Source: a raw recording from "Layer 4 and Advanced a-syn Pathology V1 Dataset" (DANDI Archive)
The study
Alpha-synuclein preformed fibrils, which seed Lewy-like aggregates, were injected into mouse primary visual cortex (V1). Neuronal calcium was imaged in vivo, in layer 4 at 3-6 months and in another mouse line at an advanced stage.

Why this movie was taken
It is one of many runs, with visual stimulation or spontaneous activity, collected to follow V1 activity. This is a stimulation run (DG, read as drifting gratings) in a live Scnn1a-Cre:GCaMP8s mouse, 3 months after injection; fibrils or control is not stated. GCaMP8s, mainly in layer 4 excitatory neurons, brightens when they fire; it does not label aggregates. Left: two-photon fluorescence. Right: same field, dF/F above each pixel's 30th percentile, black 0% to white +31%; fine speckle is noise, embossed edges are motion. The 59.6 s clip has 150 frames, 0.4 s apart, each averaging 4 raw frames (10 Hz), from raw frames 579-1178 of 1500. Frames were rigidly aligned and smoothed; bleaching was not corrected. Stimulus times and spatial scale are unknown; the clip was not chosen for its content and may be uneventful.

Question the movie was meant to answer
Do labelled V1 neurons change their calcium signal during a visual stimulation run, and if so, where, when and how much together?

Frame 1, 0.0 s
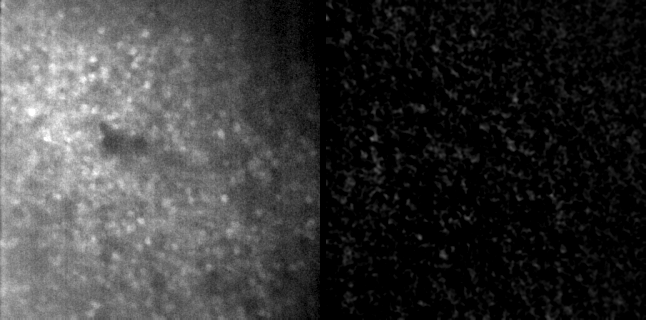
Layer 4 excitatory neurons of V1 are near their calcium baseline as the clip opens. These cells are a main target of visual thalamic axons, and they pass that drive to one another and up to layer 2/3. When one fires, voltage-gated channels admit calcium, GCaMP8s binds it and brightens within tens of milliseconds, then fades over a few hundred milliseconds or more as calcium is pumped out and the sensor unbinds; a 0.4 s frame therefore sums a burst rather than resolving spikes.

In the fluorescence view, many small somata sit packed in a haze of labelled dendrites and axons, as expected for layer 4, and an unlabelled gap among them is probably a blood vessel. Their resting brightness reflects sensor expression, depth and illumination as well as calcium, so the brightest cells need not be the most active. In the dF/F view, only faint speckle appears, with a few weak patches barely above it and no convincing soma-sized transient, so there is no sign of shared firing.

Gratings would be expected to recruit cells by orientation and direction. The run tests whether that drive is visible, and whether it is scattered or shared; the frame cannot reveal aggregates or treatment.

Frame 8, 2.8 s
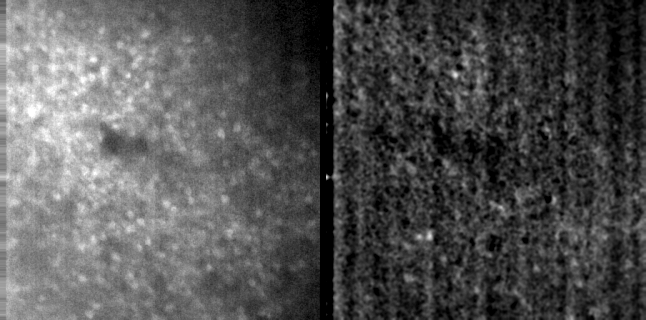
A few layer 4 neurons leave baseline one by one. The clearest soma, below the unlabelled gap, brightens by 1.6 s, peaks at 2.0 s as a compact cell-sized spot that also stands out in raw fluorescence, and is much dimmer by 2.4 s. That rise and fall fits a brief spike burst followed by calcium clearance and GCaMP8s unbinding. A few other somata are weakly raised at 2.0 s, and by 2.8 s a different close pair is bright, so recruitment looks sparse and staggered, as expected if neighbours differ in tuning or fire spontaneously.

At 2.8 s the signal also lifts across most of the field but stays low near the gap. Shared input could raise calcium in the dendrites and axons between somata, sparing the probable vessel. However, the tissue shifts sideways in this same frame, and an accompanying depth change could mimic that rise, so it is not yet evidence of synchronous firing. Without stimulus times, none of these responses can be tied to a grating.

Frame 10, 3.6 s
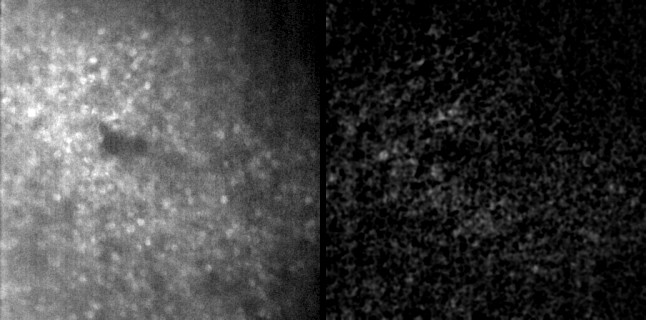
Layer 4 activity settles back toward baseline. The close pair of somata that was bright at 2.8 s is only weakly raised at 3.2 s and near the noise by 3.6 s, which fits another brief burst followed by calcium clearance, though its onset coincided with the shift.

The field-wide lift also drops by 3.2 s and is gone by 3.6 s, as the tissue returns to its earlier position and the somata look sharp again. This timing favours brain movement as its main cause. GCaMP8s could also decay this fast after a shared volley, and a moving or aroused mouse can have real changes in V1 firing, so a neural contribution is not excluded.

What remains at 3.6 s is patchy: one faint soma-sized spot beside the unlabelled gap, and weak signal along the gap's rim and below it. A few cells may be starting to fire, but the rim could reflect slight vessel displacement. None yet amounts to a clear transient or coordinated response.

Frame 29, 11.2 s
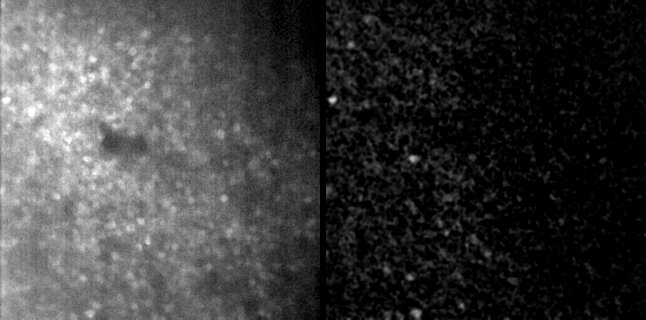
Layer 4 firing becomes clearer and briefly shared, then returns to a sparse, changing set of cells. One of a close pair well below the unlabelled gap brightens at 4.0 s; by 4.8 s its partner, a soma just below the gap, one at the field's densely labelled edge, a dense-side neighbour of that cell and a few scattered somata are bright together. Their compact shape and the dark surroundings of many argue against motion alone, so common input, perhaps a grating, could have driven them, recruiting members over about 0.8 s. The pair fades by 6.0 s and is near noise by 7.2 s.

The edge soma and its dense-side neighbour outlast them. Both sag at about 7.2-8.0 s and rise again by 8.4-8.8 s, which suggests renewed, perhaps shared, bursts rather than one slow decay. Another soma, low in the field, peaks around 7.2 s and is weak by 10.0 s; by 11.2 s a different one beside the gap is active. Such turnover fits differing tuning or spontaneous firing.

The field-wide lift at 10.0 s has gone by 10.4 s and recruits few clear somata. It comes without stripes or a sideways jump, so neuropil input is plausible, though a depth shift remains possible.

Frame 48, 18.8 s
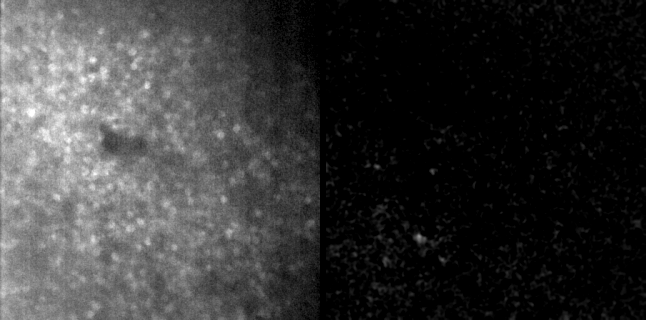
Layer 4 keeps handing activity between small sets of neurons, with near-silent moments between. The soma beside the unlabelled gap is active from about 10.8 s, dips around 13.6 s, is brightest at 15.2 s and near noise by 16.8 s. Its rebound requires fresh calcium entry, so it probably fired a second burst. The edge soma, raised since about 4 s, also reaches baseline by 16.4-16.8 s, ending some 12 s of activity.

A soma above the gap's far end is bright at 13.6 s, quiet at 15.2 and 16.4 s, and bright again at 17.6-18.0 s. The soma just below the gap that joined the 4.8 s group also fires again: it stands out at 17.6 s, peaks at 18.0 s and is fading by 18.8 s. Recurrent drive, such as a repeated grating, could explain these returns, but so few events cannot separate it from spontaneous firing.

Diffuse signal rises low on the sparse side at 13.2-14.0 s, and again at 17.2 s before spreading nearly everywhere at 17.6 s, with sharp somata and no sideways movement. That makes shared neuropil input more plausible than at 2.8 s, though depth shifts remain possible. By 18.4 s the lift is gone; at 18.8 s one modest soma-sized response remains below the gap.

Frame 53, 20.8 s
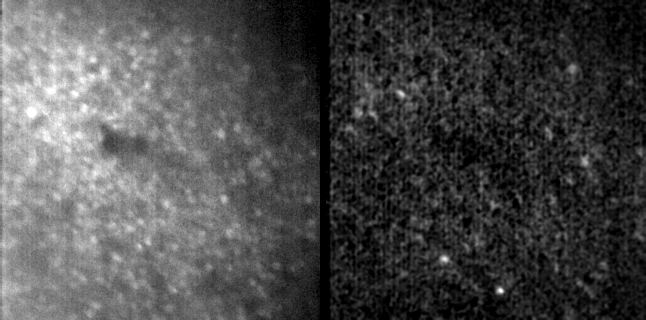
Layer 4 passes from one small active set to another, this time with overlap. The soma below the unlabelled gap that was rising at 18.8 s stays elevated through 20.0 s and fades to near noise by 20.8 s, which suggests repeated spikes holding its calcium up. Three somata around the gap join it at 19.2 s but are weak or gone by 19.6-20.0 s, as expected for shorter bursts. A soma in a far lower corner is active from 19.6 to 20.4 s.

At 20.4 s, two separated low somata brighten and remain compact and strong at 20.8 s, while the brightest resting soma peaks and then weakens. Common drive could have recruited them, but chance overlap remains possible.

The diffuse lift at 20.4-20.8 s is weaker evidence: an alignment shift appears at 20.0-20.4 s and the somata blur, so brain movement probably contributes, and small spots seen only once need caution.

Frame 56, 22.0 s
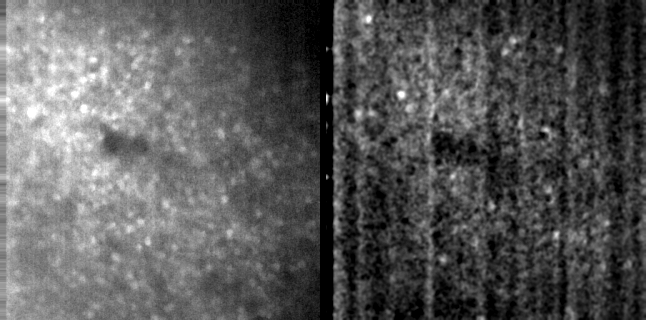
Two sets of layer 4 neurons are now active at the same time, one local and one scattered. On the densely labelled side of the unlabelled gap, one soma already weakly raised at 20.8 s brightens sharply by 21.2 s, along with a close neighbour and a nearby pair that includes the brightest resting soma. All four stay raised at 21.6 s. Two distant somata on the sparse side, one beyond the gap and one high in the field, peak at 21.2 s as well and weaken by 22.0 s, so the drive is not confined to the dense-side cluster. By 22.0 s the first dense-side soma remains strong while the others fade, so its spiking probably lasted longer. Shared thalamic or recurrent input reaching cells of similar tuning could explain this overlap, but one episode cannot exclude chance.

Activity meanwhile leaves the two low somata: both decline from about 21.2 s and are weak or gone by 22.0 s, fitting calcium clearance after a burst. Another soma near the upper edge appears at 21.6 s and strengthens by 22.0 s, continuing the staggered turnover.

The broad lift, already building at 20.8-21.2 s and strongest at 22.0 s, is not good evidence of shared neuropil firing, because alignment moved the image sideways and left vertical stripes.

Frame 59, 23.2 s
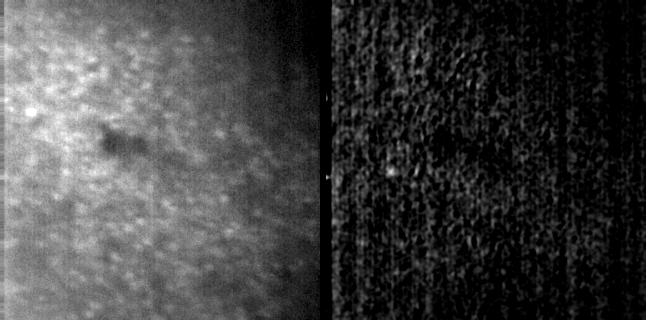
The local layer 4 group falls silent as another neuron takes over. Its longest-lasting soma dims by 22.4 s, is only faint at 22.8 s and is lost by 23.2 s; the upper-edge soma peaks at 22.4 s, then drops by 22.8 s and is gone by 23.2 s. Both fit spiking that stopped or slowed, followed by calcium clearance. A soma below them, on the densely labelled side of the gap, is weakly raised at 22.4 s, compact and bright at 22.8 s, and still visible but weaker at 23.2 s, consistent with a burst whose duration is not yet clear.

The diffuse lift persists at 22.4 s and falls by 22.8 s, although the stripes and sideways offset at 22.8 s resemble those at 22.0 s. Sideways shift alone therefore explains the lift less well than I suggested; decaying neuropil calcium or a depth change could contribute. At 23.2 s the tissue is smeared by movement, so the dark field is not evidence of suppressed firing, and weak responses could be hidden.

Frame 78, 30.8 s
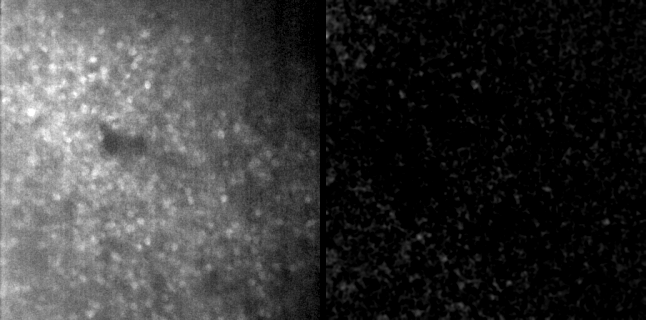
Layer 4 keeps passing activity among scattered neurons, then falls nearly quiet. The soma that took over at 22.8 s is still bright at 24.4 s and lost by 25.6 s, so its spiking was sustained for about two seconds.

With the tissue sharp again at 24.4 s, two distant somata, one near the upper edge and one well beyond the gap, are also active. The distant one is weak by 25.6 s, while the upper one is still raised at 27.2 s and gone by 28.4 s. Between them, the soma above the gap's far end that fired at 13.6 and 17.6 s gives its strongest response so far, peaking at 26.0 s and fading over the next second. Such different durations fit individual spike trains better than one shared volley.

A soma just beyond the gap's far end is raised from 27.2 s through 29.6 s, and a low soma is bright at 28.0-28.8 s. Diffuse signal rises briefly at 28.4 s and more strongly at 30.0 s, most on the dense side near the upper edge, without sideways movement; it could be neuropil calcium. By 30.8 s only faint spots remain, consistent with a lull, though a small focus change could also lower the background.

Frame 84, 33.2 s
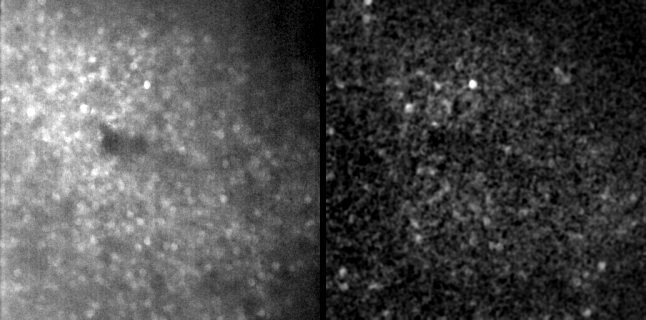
Layer 4 comes out of its lull one neuron at a time, then reaches a moment of wider overlap. The low soma that fired at 28.0-28.8 s fires first, sharp at 31.6 s and nearly gone by 32.4 s, consistent with a brief burst. One near a far lower corner brightens at 32.0 s, peaks at 32.4 s and then fades. Next to the unlabelled gap, on its densely labelled side, a soma is faint at 32.0 s, strong at 32.4-32.8 s and dimmer at 33.2 s. The recurring soma above the gap's far end is moderately raised from 32.0 s before brightening sharply at 33.2 s in raw fluorescence too, so its spiking probably intensified late.

These staggered peaks argue against one synchronous volley, although slower shared drive could recruit cells at different latencies. At 33.2 s weak spots near the edges and a diffuse lift sparing the gap appear while the somata stay sharp and the image does not shift sideways, which favours added neuropil input over movement, without excluding a small depth change. The lift at 31.2 s, with alignment stripes, is weaker evidence.

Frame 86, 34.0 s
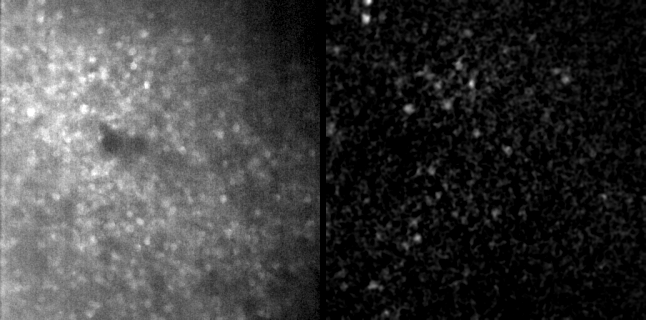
A local group of layer 4 neurons becomes active together around the unlabelled gap, then declines together within about 0.4 s. At 33.6 s a previously quiet soma on the densely labelled side brightens sharply, also in raw fluorescence, while neighbours nearer the gap and two somata beyond its far end strengthen. The soma that peaked at 33.2 s is still bright but weaker, so it probably led the group. Thin signals near the newly active somata may be calcium in dendrites or axons.

This overlap is the clearest local co-activation so far, and fits shared thalamic or recurrent drive. The diffuse lift is strongest near this group and weaker low in the field, as local neuropil input would produce, though tilt or a focus change could contribute. By 34.0 s the group is faint and the background dark; such a uniform drop may partly reflect depth. A close pair at the upper edge stays bright, so their spiking probably continues.

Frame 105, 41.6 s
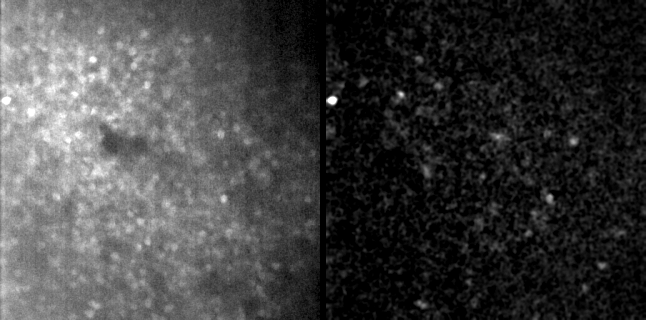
Layer 4 moves from the local co-activation to one persistently active neuron, around which scattered cells fire and recur. The group around the unlabelled gap is nearly silent by 35.2 s; one member of the upper-edge pair stays weakly raised until 36.4 s. A low close pair is active at 35.2 s and lost by 36.4 s.

The densely labelled edge soma, the same cell that stayed active from about 4 to 16 s, is raised again at 36.4 s, bright from 37.6 s, lower near 39.6 s and strong at 40.8-41.6 s. Such maintained calcium needs repeated spiking. At 37.2 s several scattered cells join, led by one below and beyond the gap. A soma at the lower edge is raised from 38.4 s, strongest at 39.6-40.8 s.

The clearest event comes at 40.8 s: two somata beyond the gap burst in the same frame, one of them also active at 37.6 s, and decay over the next second. Shared input to similarly tuned cells, perhaps a grating, could recruit them together, but one coincidence may be chance. Diffuse signal begins on the sparse side at 40.4 s and covers the field at 40.8 s without stripes, as neuropil input or tissue tilt could produce.

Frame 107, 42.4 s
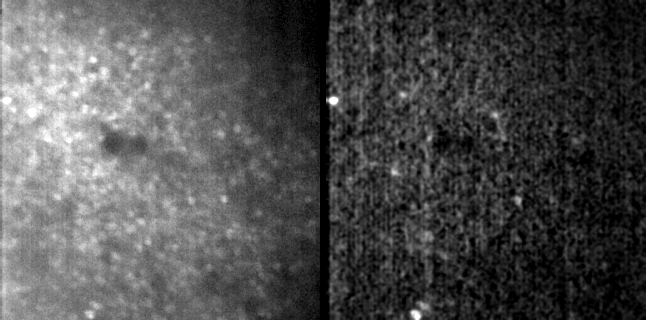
Layer 4 lets its coincidence of 40.8 s dissolve while one neuron keeps firing and a low pair becomes active. The two somata beyond the gap finish fading, one almost lost by 42.0 s and the other weakly visible until then, whereas a soma on the densely labelled side fades more gradually and is still weakly visible at 42.4 s. Unequal decay fits separate spike trains better than one shared drive ending. The edge soma stays strongly raised throughout, so its repeated spiking probably continues.

At the field's lower edge, the soma that had been active near 40 s is faint at 41.6-42.0 s and is joined at 42.4 s by a much brighter neighbour, also evident in raw fluorescence. That compact rise suggests a new burst, perhaps from shared local input.

The field-wide lift at 42.4 s arrives with an alignment shift, stripes and softened somata, so brain movement probably contributes. Small spots new in this frame, including one below the gap on its dense side, remain uncertain.

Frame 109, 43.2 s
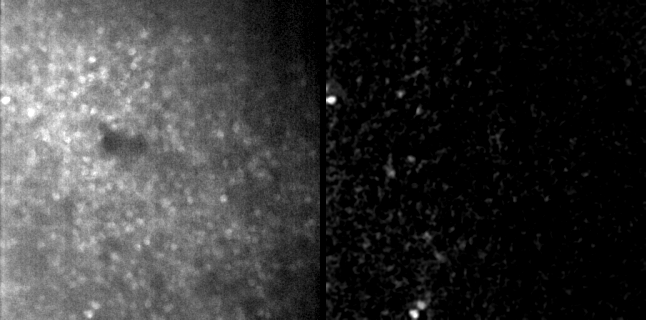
The layer 4 neurons that were active keep firing through a tissue movement, and two others produce a brief overlapping burst. The uncertain spot below the gap on its dense side now looks like a real response: this soma is compact and bright at 42.8 s, then weak by 43.2 s, as expected when calcium clears after a short burst. A soma higher on the dense side, apparently the one I described as fading, strengthens at 42.8 s before dimming, so it probably fired again. Their shared peak could reflect common drive, but movement leaves the exact timing uncertain.

The edge soma stays strongly raised. In the low pair, the brighter cell also persists while its fainter neighbour strengthens by 43.2 s, so local or similarly tuned input could be engaging both.

The diffuse lift weakens at 42.8 s and collapses at 43.2 s as the sideways offset and stripes vanish, favouring movement over shared neuropil firing. The remaining faint signal on the dense side could be neuropil calcium or tilt.

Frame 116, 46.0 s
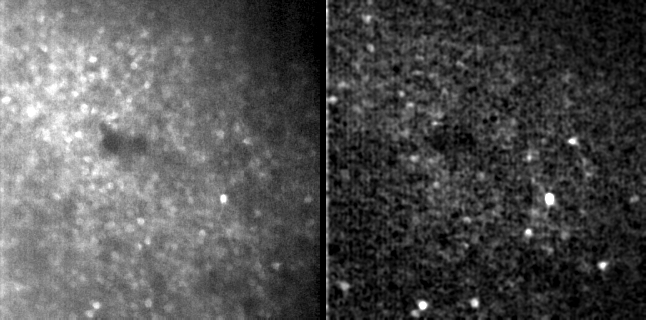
Layer 4 adds a scattered group, mainly on the sparsely labelled side, while the persistently firing edge neuron slows. The edge soma dims from 44.0 s but stays clearly above baseline, at roughly half to two thirds of its earlier level, so its spike train has probably slowed rather than ended. In the low pair, the initially fainter cell overtakes its neighbour by 44.8 s and stays bright at 46.0 s as the other fades. This exchange suggests overlapping but separate spike trains rather than identical drive.

A soma near the far lower corner rises from 44.8 s and persists. The two somata beyond the gap that burst together at 40.8 s rise together again, modestly at 45.6 s and then strongly at 46.0 s, one dramatically in raw fluorescence too. Their second joint burst within about 5 s makes chance a weaker explanation and shared thalamic or recurrent input, perhaps similar tuning, a better one. Two more low somata join them.

The diffuse lift begins at 44.8 s, before clear alignment stripes appear at 45.6-46.0 s. Neuropil calcium could contribute, but movement or depth change remains likely at the end.

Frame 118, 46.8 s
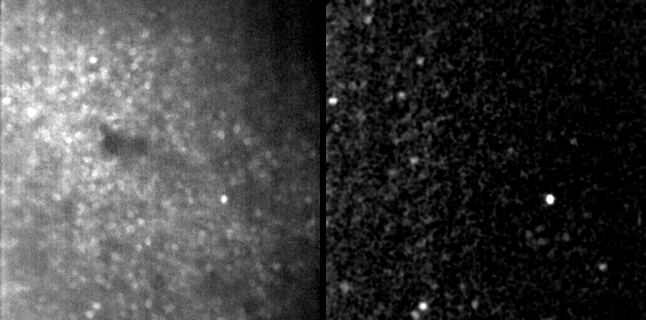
Layer 4's scattered co-activation breaks up within 0.8 s, leaving one strongly active neuron beyond the unlabelled gap. Two of its companions, one higher on that side and one just below it, are weak by 46.4 s and barely visible by 46.8 s. The far-corner soma and a low soma hold through 46.4 s before fading. These staggered declines fit bursts of different lengths better than one shared drive ending. The dominant soma saturates the dF/F display, but its raw fluorescence climbs further from 46.0 to 46.4 s and is still near that level at 46.8 s. With this sensor's fast decay, that needs continued spiking after its partners stopped, rather than slow clearance of one burst.

The edge soma brightens by 46.8 s, consistent with a spike train that had only slowed. The brighter low-pair cell also persists.

The diffuse lift falls at 46.4 s as the stripes vanish, favouring movement. The sparse side then goes darker than the dense side, so tilt may exaggerate the fading there.

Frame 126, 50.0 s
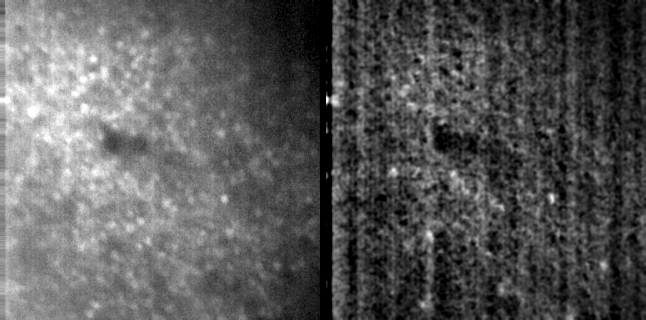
Layer 4 narrows to a few long-lasting neurons as its scattered activity subsides. The dominant soma beyond the gap stays bright through 48.4 s, drops by 48.8 s, partly recovers at 49.2-49.6 s and is still visible at 50.0 s, in raw fluorescence too. In V1, the fluorescence of jGCaMP8s neurons halves within a few tenths of a second after a stimulus ends (PMC10060165), so a decline over several seconds with a rebound means that the cell kept firing, at a falling and uneven rate, rather than slowly clearing one calcium load.

The edge soma stays raised, with modest dips that may be pauses or motion. The brighter low-pair cell holds through 48.4 s and weakens by 48.8 s. With surrounding signal nearly absent at 48.0 and 48.8 s, firing looks sparse, though depth could exaggerate the lull. At 49.2-49.6 s a soma on the dense side, just above the gap, and the far-corner soma rise again modestly, so new bursts may be starting.

The strong field-wide lift at 50.0 s accompanies sideways offset, stripes and softened somata, favouring movement over a shared volley; new spots below the gap remain uncertain.

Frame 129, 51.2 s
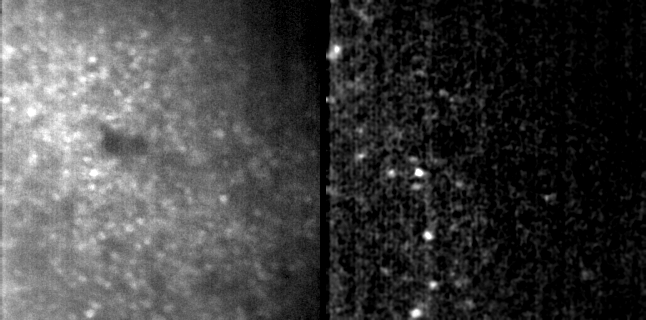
A new local group of layer 4 neurons fires together below the unlabelled gap on its dense side, settling my doubt about at least one spot there. The soma faintly raised at 50.0 s brightens by 50.4 s alongside a stronger neighbour, with a third cell just below following by 50.8 s. The strongest stays bright at 51.2 s, in raw fluorescence too, while the others dim. This close, slightly staggered onset fits shared thalamic or recurrent input, with spike trains ending at different times.

Lower down, another soma brightens by 50.4 s and persists, and a cell high on the densely labelled edge joins at 50.8 s, so recruitment extends beyond the cluster. The long-dominant soma beyond the gap fades to near noise, as expected once its spiking ends.

These compact signals outlast the diffuse lift, which collapses at 51.2 s as the tissue shifts back. The sparse side darkens most, so tilt or depth change may hide weak responses there.

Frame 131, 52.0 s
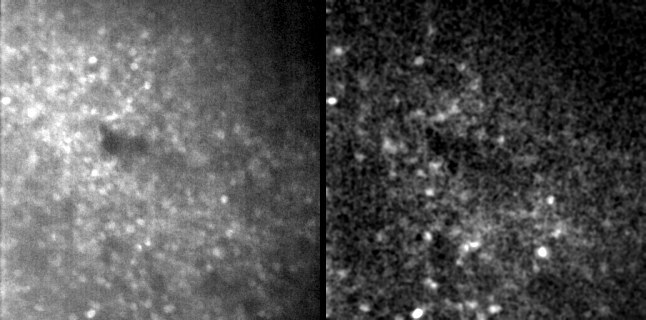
Layer 4 shifts its activity from the cluster below the unlabelled gap to a new group low on the sparsely labelled side. The cluster's strongest soma dims by 51.6 s and is faint at 52.0 s, fitting reduced spiking and calcium clearance, and the soma lower down that had persisted also fades by 52.0 s. On the sparse side, several somata are only weakly raised at 51.6 s. By 52.0 s one is very bright, with two other cells, one of them the soma that dominated at 46-50 s, and a close pair. The pair is the one that fired together at 4.8 s, and the edge soma was active then too, so some of these cells have been recruited together before. Shared thalamic or recurrent input, perhaps to similarly tuned cells, could do this.

Diffuse signal strengthens around this group while the far upper corner stays dark, as active local dendrites and axons would produce. The alignment stripes have gone and somata look sharper, so recovery from the 51.2 s movement explains some of this lift, but less readily the compact responses.

The edge soma is strong again, though its return fully into view may exaggerate its rise. In the low pair the roles have swapped: the cell that had faded by 46.0 s bursts strongly, while its formerly brighter partner is weak.

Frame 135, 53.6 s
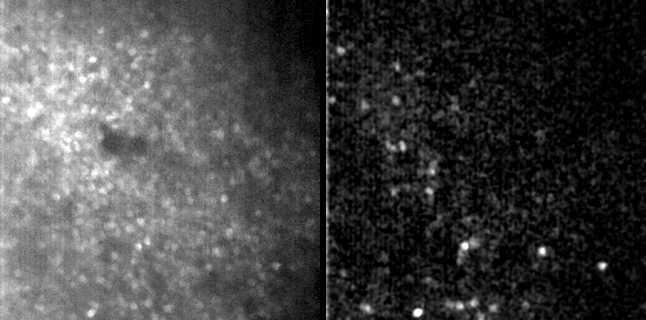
Layer 4 recruits much of its 4.8 s ensemble again, nearly 48 s later, while the sparse-side group thins. At 52.4-53.2 s the close pair, the somata below the unlabelled gap, a dense-side soma near the edge, the edge soma itself and two low cells are active, all of which fired at 4.4-5.2 s. Most were quiet through much of the interval between, so their return suggests a shared input, a repeated grating or a recurring spontaneous state; stimulus times would be needed to choose.

The very bright sparse-side soma, only weak at 4.8 s, declines slowly and is still compact at 53.6 s. In the close pair, the two cells are similar at 52.4 s, then one stays bright as its partner dims, so shared recruitment is followed by separate spike trains. The far-corner soma, which has burst several times before, rises sharply at 52.8 s and persists.

Below the gap, one soma peaks at 52.4 s and a neighbour by 52.8 s; these and several dense-side somata weaken by 53.6 s. The edge soma drops at 52.8 s, before clear stripes, so its spiking probably slowed, while the active low-pair cell stays strong.

Diffuse signal collapses by 53.6 s, most deeply on the sparse side, with stripes and offset that make movement or tilt likely contributors.

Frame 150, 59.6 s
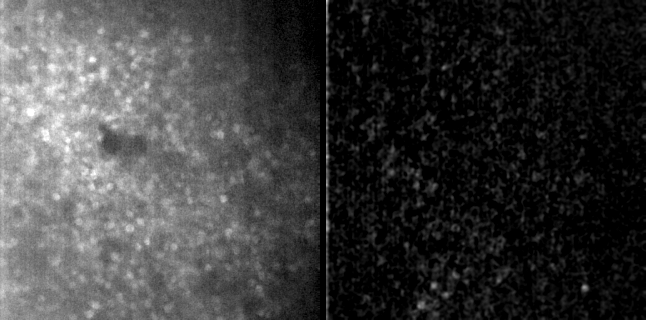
Layer 4 loses its lingering responses and ends the clip near baseline. The very bright sparse-side soma weakens by 54.4 s and is near noise by 55.6 s, and the surviving member of the close pair brightens slightly again at 54.8-55.2 s before fading, consistent with spike trains that end separately. The active low-pair cell outlasts them, strong until 55.6 s, faint at 56.8 s and near noise by 57.6 s. A dense-side soma beside the brightest resting one stays bright from 54.4 to 55.6 s.

New firing remains modest. At 56.8 s the far-corner soma is weakly raised again, and at 57.6 s a different scattered low group appears, mostly lost by 58.4 s. One sparse-side soma is raised at 58.4 s and still faintly at 59.6 s. A diffuse lift builds from 57.6 s with sharp somata, before stripes appear at its 58.4 s peak, so neuropil calcium may contribute as well as movement.

Across the clip, individual cells clearly change their calcium, sometimes together, and one scattered set active at 4.8 s partly returned near 52.4 s. Without stimulus times neither can be attributed to gratings.

